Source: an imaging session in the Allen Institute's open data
# Stop-and-go cells in area AM, and a visual cortex that favours new pictures

The most dependable movement signal in this recording comes from a visual neuron that hardly responds to pictures. It lies in the anteromedial area (AM) of a mouse's cortex, and it fired on 406 of the 445 occasions on which the animal braked to a halt while working. It did so with or without reward, with or without licking, and even in front of a blank screen. Neighbouring cells fired during the pause, and others as the mouse set off again.

The cells that did respond strongly to pictures showed a different bias. This was the animal's first day with six new pictures, mixed with two that it already knew. Of the 57 most strongly tuned cells, not one preferred a known picture, and the mouse missed most changes to those two.

## The circuit and the experiment

Primary visual cortex (V1) feeds a ring of higher visual areas. The lateromedial area (LM) is its closest partner, the anterolateral area (AL) lies just in front of LM, and AM sits on the medial side, where visual cortex merges into parietal cortex. Excitatory cells in the upper layers carry much of the traffic between these areas.

Two-photon imaging of the calcium indicator GCaMP6f followed 267 excitatory cells at once, 5.4 times a second, in a five-month-old male. There were 32 in V1, 110 in LM, 58 in AL and 67 in AM, at depths of 141 to 283 µm. V1 was sampled at one depth and the other areas at two. Activity is given either as fractional brightening (ΔF/F) or as the firing inferred from it.

The head-fixed mouse stood on a running disc. A picture flashed for 0.25 s every 0.75 s and repeated until it was swapped for another, and a lick just after the swap earned water. A few flashes were omitted. Five minutes of grey screen came before and after the hour-long task. Mean activity in V1, LM and AL reached half its peak about 0.14 s after flash onset, as expected for correctly aligned visual responses.

For 47 minutes the mouse worked, running most of the time and reporting 136 of 193 changes. To answer, it braked hard, halting about 0.3 s after flash onset and licking about 0.2 s later. Then it quit and ignored all 67 remaining changes, although it still ran in bouts. Its many fruitless stops, and its running after it quit, allow movement to be told apart from reward and from effort.

## AM cells mark the stop, the pause and the restart

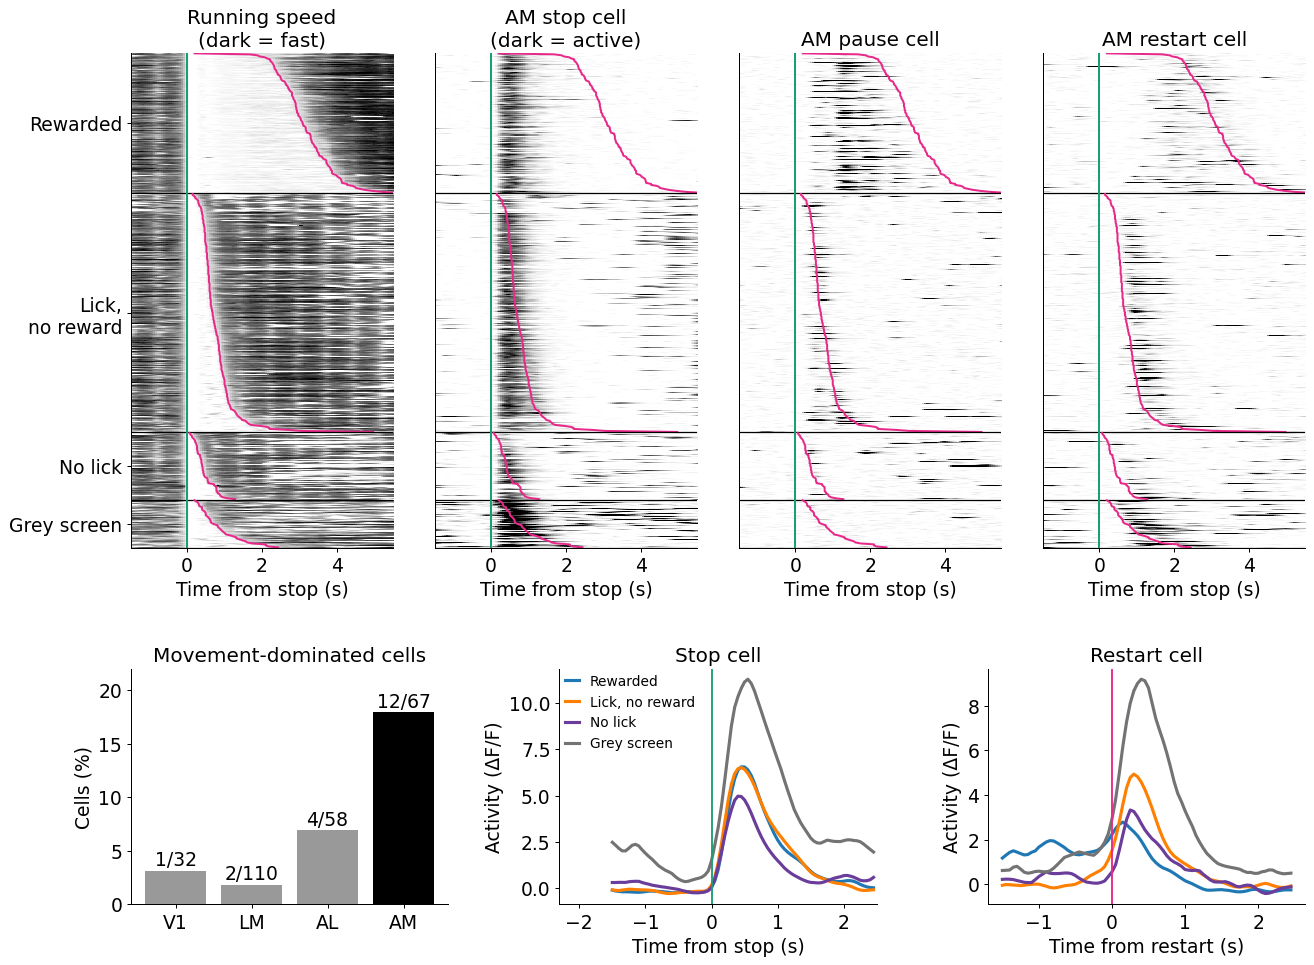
In the upper panels each row is one stop, with the halt in green and the return to running in pink. Cells dominated by movement were concentrated in AM. These are cells in which running, licking and reward predicted more held-out variance in fluorescence than the pictures did, and at least 2% of it. They made up 12 of 67 cells in AM, 4 of 58 in AL and 3 of 142 in V1 and LM together. In all 19, locomotion mattered more than licking and reward. Unrewarded stops gave the same picture, exciting 16 AM cells and only 6 of the other 200.

The AM cells divided the manoeuvre among themselves. The earliest peaked about 0.1 s after the halt. The stop cell described above peaked at 0.4 s. Three pause cells were at least 20 times more active at a standstill than during running. Two restart cells peaked within 0.35 s of the return to running, whether the pause had lasted half a second or six seconds. Two more cells were over ten times more active during running than at rest. Averaged over rewarded trials, this set would look like a timed sequence following a decision. But the early cells followed the halt and the restart cells waited for the pause to end, so its clock was the animal's own movement.

The stop cell fired on 94% of rewarded stops, 92% of stops with an unrewarded lick, 81% of stops with no lick and 94% of stops during the opening grey screen. It fired on just 1 of 31 picture changes that the mouse ran through. Two results complicate the account. Working stops were so hard that the disc usually rolled briefly backwards. After the mouse quit, its stops were gentler, and the cell answered only half of them, with a third of its former mean response. And the earliest cell responded 2.5 times more strongly to rewarded stops, which followed a picture change, than to unrewarded ones, and not at all on grey. AM therefore also holds mixtures of movement with vision or choice.

Braking shook the image, most of all in AM, but shaking is a poor explanation. The stop cell's raw brightness doubled while the surrounding tissue brightened by 9% and the typical cell in its plane did not change. (Its ΔF/F in the figure is larger because background light is subtracted.) On the quarter of stops with the least image motion it still gave 70% of its response on the quarter with the most.

Other work finds that AM combines visual and choice signals and contains some cells that respond to touch (eLife 2026, PMC13537763). The cells that marked the stop rose only after braking had begun, so they probably report it and do not command it. One restart cell, however, began to rise about half a second before the disc moved. My guess is that these cells receive input about the limbs or a copy of motor commands. Such input would tell a visual area when the body's own motion is changing the flow of the scene.

## New pictures take nearly all the strong responses

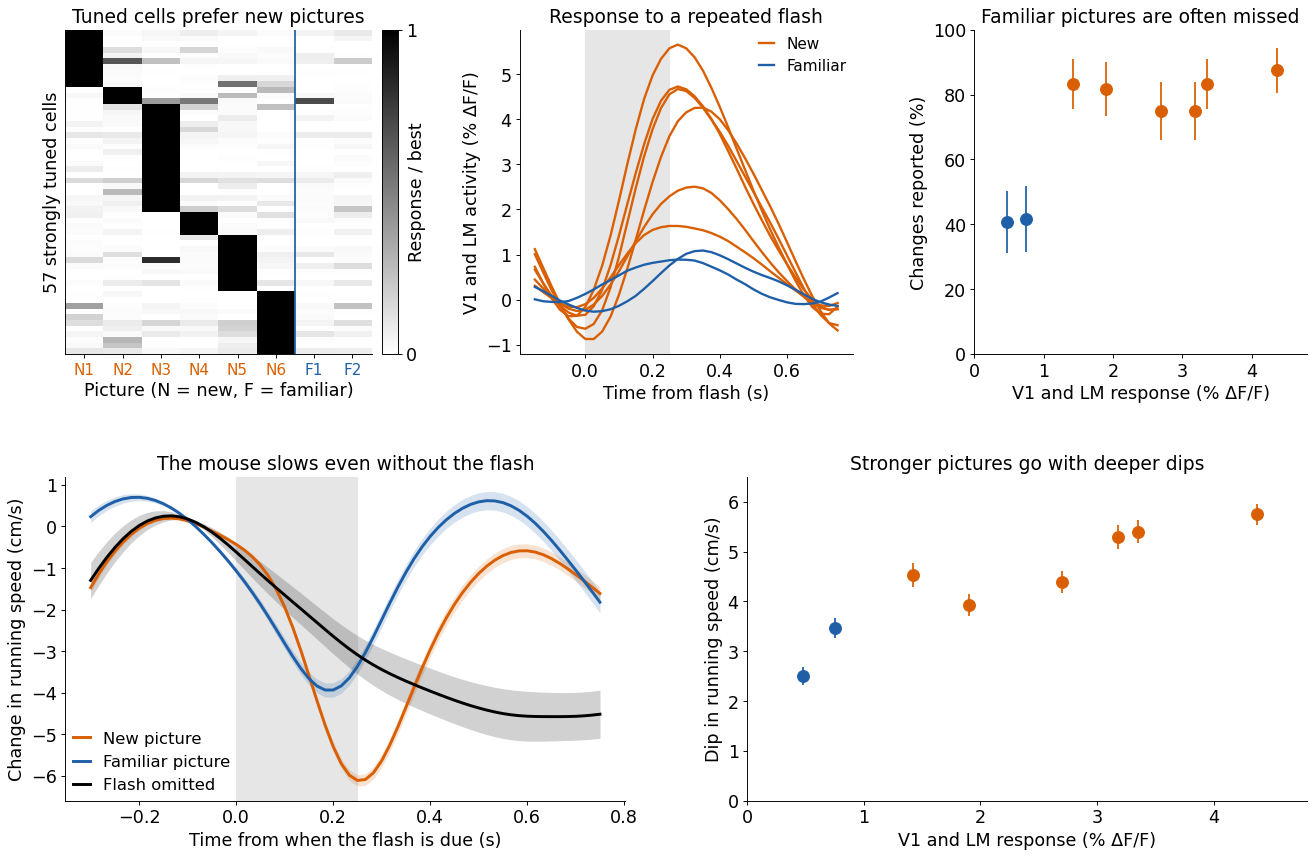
Most cells, 211 of 267, distinguished among the pictures better than chance. In 57 strongly tuned cells, spread over all four areas, picture identity explained more than 30% of the variance between one run of repeats and another. These cells were very selective. Their second-best picture typically evoked a tenth of the best response, and 56 of them kept the same favourite in separate halves of the trials.

All 57 preferred a new picture, where an even split would have given about 14 to the familiar pair. With a looser standard, 20 of the 211 preferred a familiar one. Across all V1 and LM cells, a repeated flash evoked 2.8% ΔF/F if the picture was new and 0.6% if it was familiar, and each of the six new pictures beat both familiar ones. The surrounding mesh of axons and dendrites, the neuropil, showed a threefold gap, and subtracting it in full left five of the six ahead. The familiar pictures were still represented: the population identified them on 67% and 76% of held-out flashes, against 88% for new pictures and 12.5% by chance.

General arousal does not explain the gap. The two kinds of picture alternated within seconds, the pupil was about the same size for both, and the gap remained fourfold during running without licking. It was less secure once the mouse had quit and sat still. Then it persisted in fluorescence but vanished from inferred firing, which registers mainly large bursts.

Behaviour showed the same split. While working, the mouse reported 81% of changes to a new picture and 41% of changes to a familiar one. Direction mattered: it caught 38 of 43 changes from familiar to new but only 15 of 43 from new to familiar. A downstream circuit that waits for a rise in cortical activity would make these errors, since a switch from new to familiar brings a fall. But response size cannot be the whole rule. The six new pictures were reported about equally often despite a threefold range of response. The mouse caught 36 of 49 changes from a stronger new picture to a weaker one, and 6 of 8 between the two familiar pictures. Hits and misses of the same picture did not differ reliably in their early V1 and LM response.

Weaker responses to familiar pictures are known from this task. They are accompanied by a switch in VIP interneurons, which inhibit other inhibitory cells and are driven by new pictures but suppressed by familiar ones (eLife 2020, PMC7043888). That comparison was made between sessions. Here the gap appears from one picture to the next, which suggests a picture-specific change in synapses or inhibition. With only two familiar pictures, however, their content cannot be separated from their familiarity.

## The mouse slows for every flash, and new pictures add a brake

The lower panels above show an unexpected link to the legs. Even on ordinary repeats with no licking, running dipped by about 4.6 cm/s at each flash from a speed of 29 cm/s, with the low point near 0.25 s. The dip was 5.0 cm/s for new pictures and 3.0 for familiar ones. Much of the slowing was anticipation. It began before the flash was due, and when the flash was omitted the mouse still lost 3.1 cm/s by the usual low point and then stayed slow. Compared with its own omission, a new picture added about 3 cm/s of braking and a familiar one added none. After either kind, the mouse sped up again.

Across the eight pictures, the V1 and LM response matched the dip closely, with a correlation of 0.92, or 0.86 among the six new pictures alone. After the mouse quit, the dip disappeared (0.4 cm/s), yet the cortex ranked the pictures much as before. The braking therefore did not create the cortical differences.

A plausible reading is that the mouse prepares to stop whenever a flash is due, that strong visual drive pushes it further, and that recognising a repeat cancels the stop. Motivation would gate this pathway somewhere beyond these cells. But for a given picture, flash-to-flash variation in the recorded cells did not predict the dip at all (correlation 0.01). The cortex and the legs may simply share an input that reflects how striking each picture is.

## Part of apparent adaptation is the pause to drink

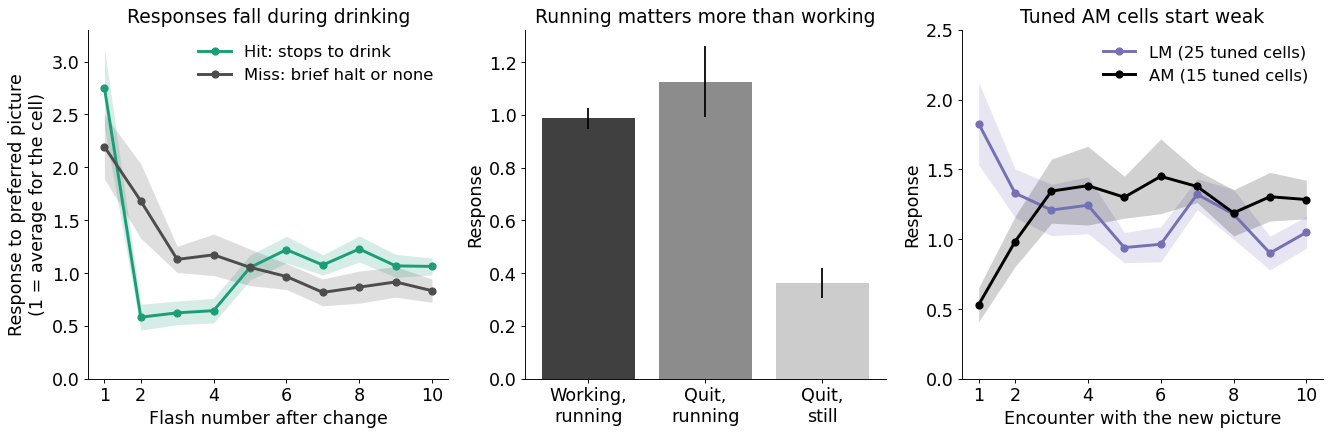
The left panel follows the strongly tuned cells through repeats of their preferred picture, in units of each cell's average inferred firing to it. After a hit, the response fell from 2.7 on the first flash to 0.6 on flashes two to four, then recovered to 1.1 although the picture kept repeating. On the 27 misses of new pictures the mouse usually halted too, but it soon ran on, and flashes two to four evoked 1.3. The response was lower after hits in 41 of 57 cells. The trough coincided with the three-second pause to drink, during which the pupil narrowed by 4%.

The period after quitting, in the middle panel, suggests that stillness is enough to cause this. The same cells responded at 1.1 when the mouse ran, as strongly as during work, and at 0.36 when it sat still with a smaller pupil. Running and its accompanying arousal mattered more to these cells than doing the task. Across the whole V1 and LM population, inferred firing halved during drinking and fell by 70% in stillness, while flash-locked fluorescence fell by only about a fifth, so the effect bears mainly on large responses. The tuned cells were also identified in a mostly running animal, which favours cells that like running.

Real history effects remained, and they ran both ways. Twenty-nine cells responded more than twice as strongly to the first flash as to late repeats. Fourteen did the reverse, responding less than half as much at first and building up, by the third flash after a miss and by the sixth after a hit. This trait was stable across separate halves of the trials (rank correlation 0.86). Whether the preceding picture had been new or familiar made no difference to the first response.

Depressing synapses have been proposed as the short-term memory behind this task (PLoS Computational Biology 2021, PMC8480767) and could produce the first-flash cells. The build-up cells need something else, perhaps inhibition that tires faster than excitation. Running is known to raise visual responses, although the part played by each interneuron type depends on context (eLife 2016, PMC5030095).

## Tuned AM cells grow more responsive within minutes

The right panel above follows the tuned cells through successive encounters with their preferred new picture, an encounter being one run of repeats. A pure novelty signal should be largest the first time. LM behaved that way on average: the inferred firing of its whole population was 2.2 times as high on the first encounter as on the third to fifth, about six to nine minutes into the task. But its flash-locked fluorescence hardly changed, and familiar pictures also began 1.8 times higher, so much of this early fall may reflect settling into the task. LM then held steady, and after more than half an hour it still favoured new pictures fourfold.

The tuned cells of AM went the other way. Fourteen of 15 responded less on the first encounter than on the third to fifth, and their mean rose from 0.5 to 1.3. The mouse ran more slowly at first, but the rise was just as large after allowing for running and licking. It was too quick to be explained easily by the slow drift of the tissue.

One guess is that AM acquires its responses to new pictures through rapid strengthening of inputs from areas that respond at once. The evidence is thin. Each picture has only one first encounter, and all six fell in the opening two and a half minutes, so settling into the task could explain this rise too. AM as a whole rose only about 15%, although it showed none of LM's fall.

## Omission cells behave like running cells released from the flash

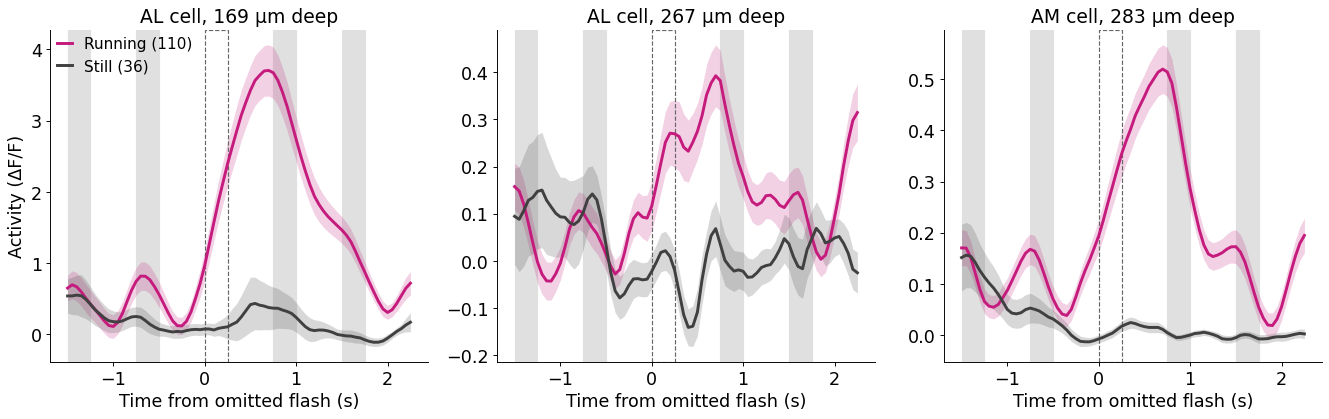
Only three cells, two in AL and one in AM, responded clearly when a flash was left out. A few others responded weakly, not all of them only during running. The three were three to six times as active in the empty slot as in a normal one, which makes them look like detectors of a broken prediction.

Their other behaviour argues against that. When the mouse was still, their activity in the empty slot was about a tenth or less of its running value. During running they began to climb in every grey gap, before the next flash was due, and each flash cut them off. An omission simply let the climb continue. They were also active during running on the plain grey screen, when no flash was expected, though at very variable levels.

The simplest mechanism is excitation tied to locomotion, interrupted by inhibition from each picture. Electrical recordings in this task likewise find that visual cortical firing ramps through omissions with no distinct response at the expected time (Science Advances 2025, PMC12094227). The mouse licked on just 1% of omissions, but on 42% of the flashes that followed one, against 9% of ordinary repeats, as though it mistook them for changes. V1 and LM gave no extra burst to explain this. Their fluorescence rose twice as far as usual, but from a lower baseline and to no higher a peak, and their inferred firing was no greater.

## Shared fluctuations follow picture preference

With the average effect of the stimulus set aside, the cells shared little, although measurement noise lowers all such estimates. Pairs in one imaging plane correlated at 0.014 and pairs in different areas at 0.008. The strongest common pattern held under 2% of the variance. Pupil size and eye position explained more than 2% of additional variance in only a handful of cells.

Strongly tuned cells with the same favourite were the exception. While that picture was repeating, their flash-to-flash fluctuations correlated at 0.066 within an area and 0.021 between areas, after allowing for running, licking, pupil and gaze. Pairs with different favourites gave 0.011 and 0.005. A few pairs were tightly coupled, including a V1 cell and an LM cell at 0.38.

Cells with similar responses are known to connect preferentially, both within and between visual areas (Nature 2025, PMC11981947). Such wiring could supply small ready-made groups for a picture never seen before. Common input would give the same result, and correlations are also easier to detect when both cells are active.

## How far this reaches

These are results from one mouse on one day, with one small patch of each area. The cells were those active enough to be detected, and the named types in AM rest on one to three cells each. The tissue drifted slowly sideways during the hour, so changes in single cells over tens of minutes are not interpreted here. The firmest observations rest on hundreds of repeated events: AM cells tracked the phases of stopping and starting, two familiar pictures drew far less activity than six new ones, and the pause to drink halved the responses of the best-tuned cells.

